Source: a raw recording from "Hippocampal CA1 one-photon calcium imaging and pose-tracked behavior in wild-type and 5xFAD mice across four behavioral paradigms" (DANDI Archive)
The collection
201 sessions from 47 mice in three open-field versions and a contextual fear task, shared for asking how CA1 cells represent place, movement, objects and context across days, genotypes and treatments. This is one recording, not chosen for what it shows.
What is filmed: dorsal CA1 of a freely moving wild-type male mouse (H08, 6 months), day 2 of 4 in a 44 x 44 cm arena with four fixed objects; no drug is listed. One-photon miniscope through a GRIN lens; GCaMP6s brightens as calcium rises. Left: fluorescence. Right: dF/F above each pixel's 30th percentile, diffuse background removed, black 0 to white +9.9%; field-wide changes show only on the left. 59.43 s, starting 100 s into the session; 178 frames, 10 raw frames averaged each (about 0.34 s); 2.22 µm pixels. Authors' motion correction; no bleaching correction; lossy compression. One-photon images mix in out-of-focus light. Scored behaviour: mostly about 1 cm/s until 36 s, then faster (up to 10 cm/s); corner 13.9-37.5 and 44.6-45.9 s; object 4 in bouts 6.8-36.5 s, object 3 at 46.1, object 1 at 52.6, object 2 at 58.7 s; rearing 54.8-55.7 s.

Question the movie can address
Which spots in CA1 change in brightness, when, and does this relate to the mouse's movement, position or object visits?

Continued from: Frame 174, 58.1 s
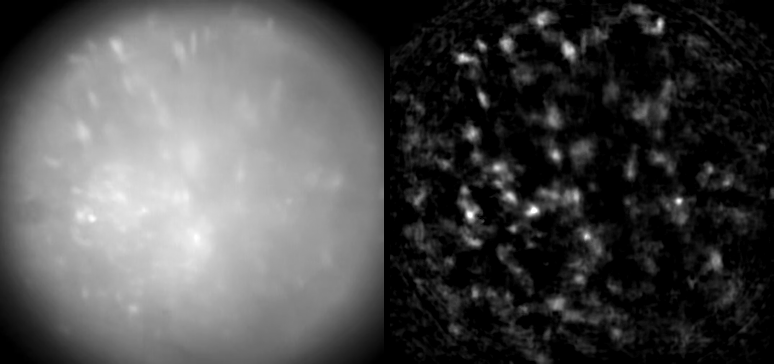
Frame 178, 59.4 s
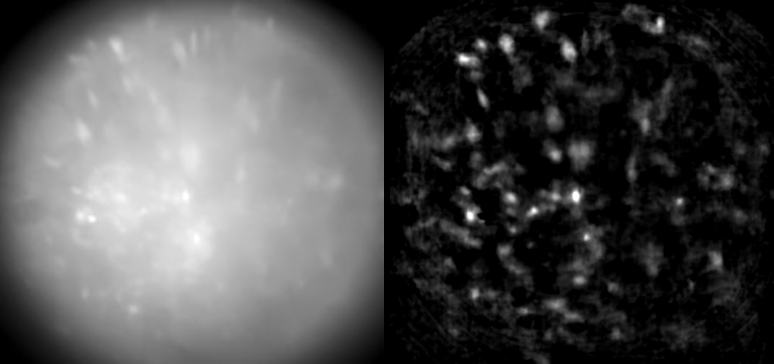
One CA1 cell at the central end of the multi-lobed band now fires strongly, so the band noted at 58.1 s contains at least one distinct neuron as well as blur. This cell is compact and bright by 58.4 s, brightens further by 58.8 s and stays intense to 59.4 s, also in raw fluorescence, which suggests repeated spiking. It lies within about 2 µm of the central signals at 11.8, 25.5 and 34.6 s, so one neuron has probably fired in several settings. Its rise begins before the scored object 2 visit at 58.7 s, so contact did not start it; approach, position or running could have, and contact might help sustain it.

Meanwhile the cell that brightened during the rear keeps fading, and the right-hand cell finally dims after about five seconds, consistent with less firing and calcium clearance. Several cells near the top stay bright. The cluster cell does too, but a sharp dark notch beside it suggests some tissue shift.

Over the minute, CA1 activity turns over among small groups during both slow and faster movement, with many cells returning. The raw glow follows speed, but it need not report spikes. Five object 4 bouts give no cell that responds each time, and single visits to the other objects leave position, speed and contact unseparated.

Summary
CA1 pyramidal neurons receive CA3 and entorhinal input under strong local inhibition, and GCaMP6s summarises their recent firing. Over this minute, small sets of cells became active and fell quiet at different times, and many returned later. After a brief run at the start, the mouse moved slowly until about 36 s, while activity passed among scattered cells, a lower-left group (about 8-20 s) and the left-hand cluster, whose upper cell stayed bright for long periods. Activity kept turning over inside the corner (13.9-37.5 s). Most transients took 2-5 s to halve, so only longer or renewed brightness points to repeated firing.

As the mouse sped up and left the corner along the wall, many cluster and nearby cells dimmed, and by 42 s few cells were strongly lit. A row below the centre was active around 43-48 s, then cells near the top and right around 49-54 s, a scattered group around the rear (54.8-55.7 s, overlapping the object 1 visit), and a strong central cell from 58.4 s. Part of the later pattern, especially resting-bright spots near the top, may reflect the rising field-wide glow, tissue movement or focus.

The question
The movie answers this partly. It shows clearly which spots change and when: the lower-left group at 8.1 s, the left-hand cluster throughout, the row at 43.6-46.0 s and the central cell at 58.4-59.4 s are good examples. The clearest link to movement is the raw glow, which rises and falls with speed (correlation 0.83 over 2 s averages). No single cell can be tied to behaviour. Turnover at 15.1-36.6 s shows that corner occupancy alone does not fix the active set. Object 4 has five bouts: one cluster-side cell came on in the first two but not the later three, and no cell examined responded in more than three, close to what shifted bout times give. Several onsets precede the scored visits to objects 1 and 2, so contact cannot start them. Objects 1-3 have one visit each, so object, position and speed remain confounded.

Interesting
1. The raw glow is high during the opening run (about 7 cm/s), falls while the mouse is slow, climbs by about a third to a peak at 54-55 s after the fastest running, and then falls again. Its recovery argues against bleaching alone, and the match is slightly better if glow lags speed by about 2 s. All five other recordings checked show the same sign, one only weakly. Running-related neuropil calcium could explain it, but so could blood flow or focus: CA1 blood volume in running rats peaks about 1.6 s after speed [PMC7713412], and even calcium-insensitive GFP brightens at running onset in mouse cortex [PMC12119086]. I am confident of the link, not its cause; a calcium-independent reference channel would test it.

2. The central site bright at 11.8-13.8 s is bright again from 25.5, 34.6 and 58.4 s, within a few micrometres, by the wall, in the corner and in the centre zone. Other sites also return, such as the one below centre at 5.7 and 31.2 s and the one above the cluster at 27.9, 34.6 and 49.4 s. One neuron may fire in several settings, or overlapping cells may. Confidence is moderate; footprint extraction and position maps over the full session would test it.

3. Adjacent cells sometimes swap activity, as below the centre at 34.6-35.3 s. Local inhibition or different inputs could do this, as could chance or slight refocusing; two-photon work found that neighbouring CA1 cells share place tuning no more than distant ones [PMC12933062], so unrelated tuning is the simplest reading. Confidence is low; test many demixed pairs against time-shifted controls, then use two-photon imaging with interneuron silencing.

